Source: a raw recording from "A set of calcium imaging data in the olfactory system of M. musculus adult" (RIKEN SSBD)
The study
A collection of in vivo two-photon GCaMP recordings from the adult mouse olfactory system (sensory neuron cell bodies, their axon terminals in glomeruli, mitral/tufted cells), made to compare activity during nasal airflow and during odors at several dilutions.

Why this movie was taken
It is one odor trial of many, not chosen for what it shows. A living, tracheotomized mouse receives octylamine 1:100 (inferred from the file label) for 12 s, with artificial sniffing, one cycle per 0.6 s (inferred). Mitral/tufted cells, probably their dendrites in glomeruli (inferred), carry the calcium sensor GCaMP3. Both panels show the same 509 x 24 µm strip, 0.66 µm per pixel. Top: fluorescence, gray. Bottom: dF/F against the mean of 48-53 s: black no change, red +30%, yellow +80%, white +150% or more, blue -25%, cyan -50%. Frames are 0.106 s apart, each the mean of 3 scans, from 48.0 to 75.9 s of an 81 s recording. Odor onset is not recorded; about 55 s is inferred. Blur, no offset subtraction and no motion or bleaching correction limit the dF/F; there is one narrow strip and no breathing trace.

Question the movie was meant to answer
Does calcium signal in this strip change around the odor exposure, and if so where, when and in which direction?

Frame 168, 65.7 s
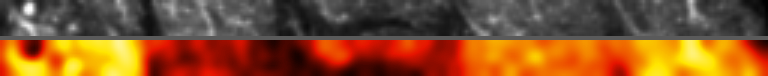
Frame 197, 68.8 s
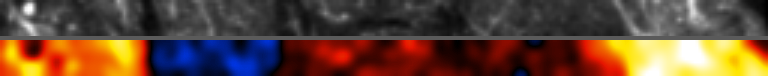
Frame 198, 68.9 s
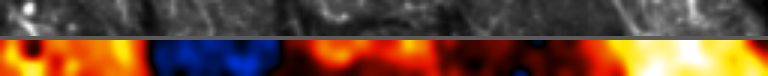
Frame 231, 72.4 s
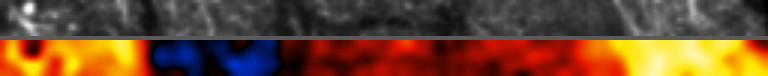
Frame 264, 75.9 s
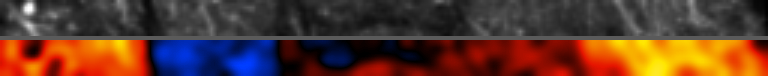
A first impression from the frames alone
Sniff-paced excitation turns into nearly steady excitation at the inferred odor end and persists for about 8 s. Seen: the first glomerulus keeps about 60-70% dF/F while its sniff pulses shrink from about 33% to 12% and then almost vanish. The far end rises to about 118% as its pulses fade, then declines slowly. The late-recruited territory still beats at 75.9 s, so inhalation still reaches the bulb. Inference: the lingering signal is not renewed by each inhalation. It could be tonic sensory input from odor held in mucus, persistent activity within the glomerulus, or loss of the inhibition that carved the pulses. Sensor saturation is an unlikely cause, because the first glomerulus pulsed strongly at similar levels during odor.

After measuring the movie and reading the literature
Smell signal lingers steadily after odor ends
In all four trials of one odor in one field of view in a mouse's olfactory bulb, two neighboring areas stayed strongly active for at least 8 seconds after the odor's inferred end while their pulses with each artificial sniff shrank to less than half.

Three things could not be tested: whether the effect is absent in blank trials, whether sensory axons carry it, and whether airflow changed when the odor valve closed. All data come from four trials of one field, odor and dilution.

Within those limits the observation stands. Output neurons of the olfactory bulb normally pulse with inhalation. The late-recruited territory drops 11.99-12.09 s after onset, matching the 12 s exposure. From then on, in 4 of 4 trials, the first territory stays near its odor level, 58-72% dF/F in the last window against 61-73% in late odor, while its pulses shrink. Every odor window exceeds every post-odor window: at least 19.5-24.4% against at most 7.5-13.6%. The left edge behaves likewise. At the same sensor level the first territory still pulses several times more strongly during odor, so saturation does not explain it. The far end also rises and loses pulses in 4 of 4, but saturation is not excluded there.

Some results limit the story. First-territory pulses fall to about their pre-odor size or a little below, so the loss is of the odor-driven part. They fade over seconds. The suppressed second glomerulus loses most of its pulse too, while the third rebounds and pulses strongly for about 3 s. The strip is in a reproducible post-odor state rather than a set of isolated plateaus. The late territory still beats at a nearly stable phase, so some inhalation rhythm reaches the bulb, though its strength is unknown.

A further observation is that pulses at the left edge and in its soma-like spot return reversed by 164-178 degrees, in 4 of 4 trials and above the null. The reversal survives without the heavy blur but is not seen in the neighbouring first territory. Small sniff-locked movement near the bright spot cannot be fully separated from brightness.

The cause is untested. I favour odor lingering in the nose or mucus with continuing inhibition, at about even odds. Activity sustained within the bulb is the main rival. Averaging and excerpting could not make the effect, but the excerpt ends before recovery, so "at least 8 s" is a lower bound.

Persistence is known: the title of Patterson and colleagues 2013 says so, though I could not open it. The nearest paper I opened reports transient offset responses in juxtaglomerular cells. What I did not find is a kept mean with a lost odor pulse, or the reversal. The likely source, Iwata and colleagues 2017, was unreadable, and may plot these trials. This is a repeatable refinement of a known effect.

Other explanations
Activity persisting within the bulb (recurrent glomerular excitation, external tufted cells, centrifugal input): about 25%. For: abrupt change at offset, far end rising while its neighbour falls. Output imaging alone cannot separate it from the first explanation.

Release of inhibition that carved the pulses: about 12% as sole cause. For: at the left edge the new level (59% in trial 13) is near the odor peaks, and the far end rises. Against: the first territory settles near the odor mean, not its peaks, and the second glomerulus stays suppressed.

Altered flow amplitude or sniff shape at valve closure: about 10%, more as a contributor. For: the second and late territories lose pulses too. Against: the third pulses as strongly or more for about 3 s, and the late territory's phase is stable. No flow trace exists to settle it.

Sensor saturation: below 5% in the first territory and unlikely at the left edge. Not excluded at the far end, whose post-odor level exceeds nearly all odor levels.

Slow sensor decay: below 5%; the first territory fell by 25-30% dF/F in about 0.3 s during odor.

Movement: below 5%. No step at offset. The soma-like spot's centroid barely moves with sniffs at baseline (at most 0.12 displayed pixels) but shifts by 1.0-1.5 in odor and 0.2-0.8 after. That goes with brightness changing around it, yet a small movement contribution to the edge rhythm cannot be fully separated.

Dendrites out of step, or changed sniff rate: below 5%.

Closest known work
Nearest opened: PMC3578271 (passages read): juxtaglomerular cells with transient calcium rises at odor offset. Same: an offset-related rise, like the third territory's rebound. Differs: cell type, transient, no sniff-pulse measurement in the passages read. What is left as new relative to it: mean kept with the odor-driven pulse lost, and the phase-reversed pulse.

Nearest by title, not readable: Patterson, Lagier and Carleton 2013 PNAS (PMC3761593; not in the open collection). Its title, cited in PMC4672005, says bulb odor representations persist as an odor afterimage. Persistence is therefore known; whether it reports loss of sniff pulsing could not be checked.

PMC4672005 (passages read): mentions afterimages; studies adaptation of mitral/tufted spikes; no post-odor plateau test in the passages read.
PMC6768483 (passages read): some lateral glomeruli respond after a low odor concentration, and lateral ones also respond to pressure change. Differs: high concentration and sustained here.
PMC6397952 (passages read): mitral/tufted cells sensitive to concentration decrements; no lingering plateau in the passages found.
PMC3610170 (passages read): offset responses in awake mice can come from sniff bursts; sniff frequency is constant here.
PMC7378796 (passages read): sniff-locking of sensory and output neurons; no post-odor loss in the passages read.
PMC11908152 (opened): abstract reports monotonic and non-monotonic concentration responses; no offset data found.
PMC4585128 (abstract only): weaker responses after 30 s odor reflect reduced peripheral input; opposite sign.

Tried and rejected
- Saturation in the first territory: rejected by level matching. At the far end the same test had too few matches to count.
- Dendrites falling out of step: per-column amplitudes stay small.
- Tissue drift: about 1 um at most, no step at offset. Sniff-locked movement: absent at baseline, not fully separable from brightness in odor.
- Sniff rate: about 1.66-1.68 Hz before, during and after where pulses are clear.
- Repeated frames, display clipping: rejected.
- Averaging and excerpting: averaging 3 scans (0.106 s) would reduce a 0.6 s rhythm by only about 5% (calculation), equally before and after. The 4 um blur did not create the edge reversal, which is present in the gray panel. The excerpt starts at 48 s and ends at 75.9 s, so it hides recovery and sets the 8.5 s minimum. The unsubtracted detector offset and fixed gray display make absolute dF/F uncertain; comparisons within a territory do not depend on this. Single projection plane: out-of-focus signal cannot be excluded.
- Phase reversal elsewhere: first territory and far end pulses were too near the null; one 5 um bin at the extreme edge in trial 11 was also below it.
- Early window 70-72 s: edge pulses only 2.9-6.4%, phase less consistent.
- Trial 10 could not be opened.

